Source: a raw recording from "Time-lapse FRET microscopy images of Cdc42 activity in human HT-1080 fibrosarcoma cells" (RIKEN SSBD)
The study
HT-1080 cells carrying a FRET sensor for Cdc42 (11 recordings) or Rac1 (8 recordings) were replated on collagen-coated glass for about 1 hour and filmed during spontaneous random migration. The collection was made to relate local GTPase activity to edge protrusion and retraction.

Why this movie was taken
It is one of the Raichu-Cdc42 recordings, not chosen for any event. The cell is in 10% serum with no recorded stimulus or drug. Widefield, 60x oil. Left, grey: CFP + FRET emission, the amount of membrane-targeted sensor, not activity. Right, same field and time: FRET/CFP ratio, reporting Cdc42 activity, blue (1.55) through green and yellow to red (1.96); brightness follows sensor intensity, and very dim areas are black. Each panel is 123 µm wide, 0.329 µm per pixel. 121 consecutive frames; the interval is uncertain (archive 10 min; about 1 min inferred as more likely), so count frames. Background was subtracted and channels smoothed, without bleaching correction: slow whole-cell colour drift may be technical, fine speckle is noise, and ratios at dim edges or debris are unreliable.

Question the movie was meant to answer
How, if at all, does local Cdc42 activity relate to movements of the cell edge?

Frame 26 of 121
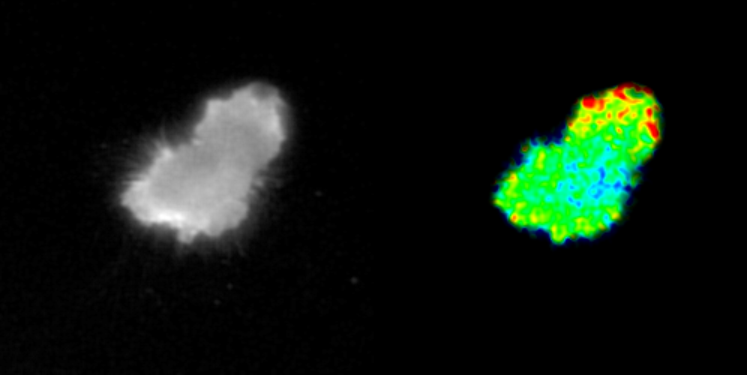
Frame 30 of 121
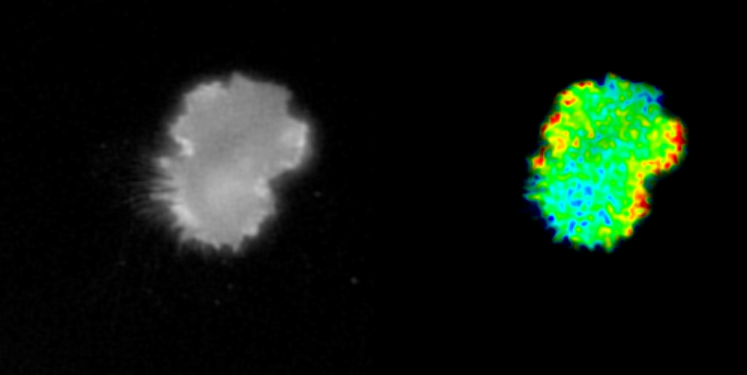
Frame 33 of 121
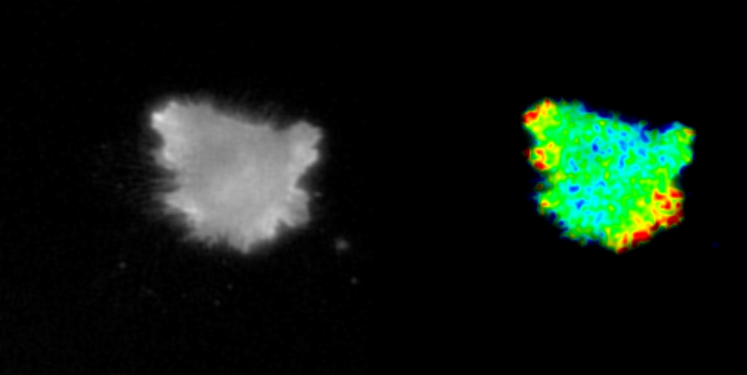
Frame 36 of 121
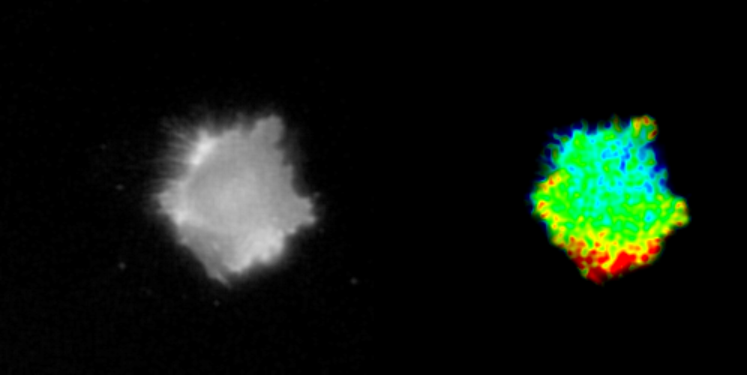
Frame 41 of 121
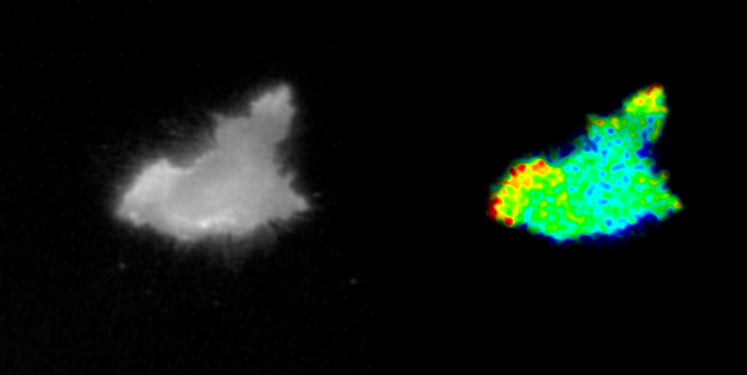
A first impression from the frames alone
A zone of active Cdc42 and protrusion travels about halfway round the cell edge. Seen: the most active part of the edge shifts in one direction from frame to frame (frames 31, 33, 35-36, 38, 41), and protrusion moves with it. Edge left behind quiets and later withdraws. The zone is faint around frames 39-40, so continuity there is the weakest link. Known: excitable Rho GTPase-actin networks can support travelling waves along edges. Inference: this could be one lateral wave, or neighbouring sites switching on in turn because quiet edge behind is refractory. My notes found longer-lasting stationary zones in three other cells, so this may be a mode that only some cells enter.

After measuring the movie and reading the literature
Active Cdc42 and protrusion shift around cell edge
In one crawling cancer cell, the stretch of edge that pushes out and is rich in active Cdc42 shifts sideways round about two-fifths of the outline, probably in two linked steps, much like the wave-like edge behaviour that the likely source paper already describes.

Against the claim first. One event in one cell was named, and a tracker that follows overlapping active patches does not join it into one zone: the first patch ends at frame 37 and a second begins that frame further round. The number of long patch tracks is no greater than in null fields in any of 4 movies. The band taken alone is only p about 0.01-0.03, without allowance for having been picked by eye.

What stands is an ordered sideways shift. High ratio and outward movement begin on the upper-right lobe, pass down the right flank and the bottom, and reach the left flank between about frames 29 and 40. The leading border covers about 42% of the outline; ratio onset is ordered over 16 of 16 sampled markers at about 9 um per frame, protrusion less strictly. The edge behind falls quiet and retracts. Over the whole movie both signals show more travelling structure than 100 null fields with the same patch size and persistence, and more ordered-onset windows than any of 25. Among three other movies, only cell03 is clear in edge movement and no movie passes in both channels.

The break lies at frames 37-38, not at 39-40 as first read: the ratio maximum dwells at the bottom and then appears on the left flank with a weak bridge. Lateral spread with a step and independent neighbours firing in turn therefore both remain possible. Cause is untested. The refractory idea is not supported as a long-lasting state, since retracted edge protrudes again from frame 44 and is active by frame 46. My own earlier reading, that the zone bounces back, did not survive its test in this cell.

Could processing have made it? Frames are consecutive and none repeats. The 0.64 um smoothing is far smaller than the roughly 75 um course, and ratio clipping affects 0.7% of edge bins. This is widefield imaging, so thickness contributes and ratio correlates moderately with intensity, but edge displacement shows the shift without using the ratio. Coarse frame spacing can hide or create the step at frame 37.

PMC4669460, opened, is the nearest paper and very likely the source. It maps displacement and Cdc42 activity round the perimeter, finds that protrusion precedes activity (here 4 of 4 cells agree, by 0.5-1 frame), and reports laterally propagating, wave-like protrusion in back-and-forth cells and restricted protrusion in persistent ones. That covers both the travel and the 'mode only some cells enter'. What is left is the stepwise course of a single event, a small detail.

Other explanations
1. Two (or more) neighbouring sites switching on in turn without lateral transmission (about 30%). For: the break at frame 37, a dwell of the maximum at markers 75 and then 53, tracker splitting. Against: nearly monotonic ratio onset over 16 sampled markers; ordered-onset windows above null (26 against at most 23).
2. Refractory edge behind gives the direction: untested here. For: edge left behind quiets and retracts; negative temporal autocorrelation at about 6-10 frames. Against a long refractory state: markers 66-92 protrude again from frame 44 and are active from frame 45-46.
3. Chance alignment of persistent patches, or geometry and drift (about 7%): unlikely for the whole movie, but not excluded for this one band.
4. Thickness or ratio artefact (about 3%): ratio and intensity correlate (r 0.42-0.48), but intensity at the maxima is 0.97-1.29 of edge mean and displacement, which does not use the ratio, shifts too.

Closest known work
PMC4669460 (opened): nearest; same cell line and sensor, very likely the same recordings. Same: lateral wave-like protrusion, protrusion preceding activity, wave versus restricted cells. Left over here: the stepwise course of one Cdc42 event, which is a detail and not a new behaviour.
PMC3914813 (opened, passages): reviews lateral waves around spreading cells and bulges splitting and travelling along the edge (V-state), with an excitable actin model; no Cdc42 mapping in passages read.
PMC6413885 (opened, passages): Dictyostelium signalling/actin waves that coordinate protrusions laterally, annihilate and can stop on their own; different organism.
PMC7380942 (opened, passages): Rac1/RhoA waves from front to rear through the cell, not along the edge.
PMC7929972 (abstract only): GTPase models with spots, stripes and spiral waves.

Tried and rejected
- A single zone circling and then bouncing back (my earlier reading): withdrawn after a check split it at frame 37 and the reversal count was within null.
- 'Faint at frames 39-40': wrong.
- A check returned nothing; its test was rewritten as a check.
- A check linear onset fits gave meaningless slopes because end markers were already active; repeated on interior markers in a check, which introduces selection, checked in a check.
- Row-shift shuffles are beaten by any persistent patch and were not used as evidence of travel.
- The return movement is ordered (rho 1.00), but crossings were found at only 6 of 9 markers (ratio) and 5 of 9 (movement).
- Ten searches (7, 12, 13, 20-23, 25, 26, 30) cover titles and abstracts only, so absence there is weak.

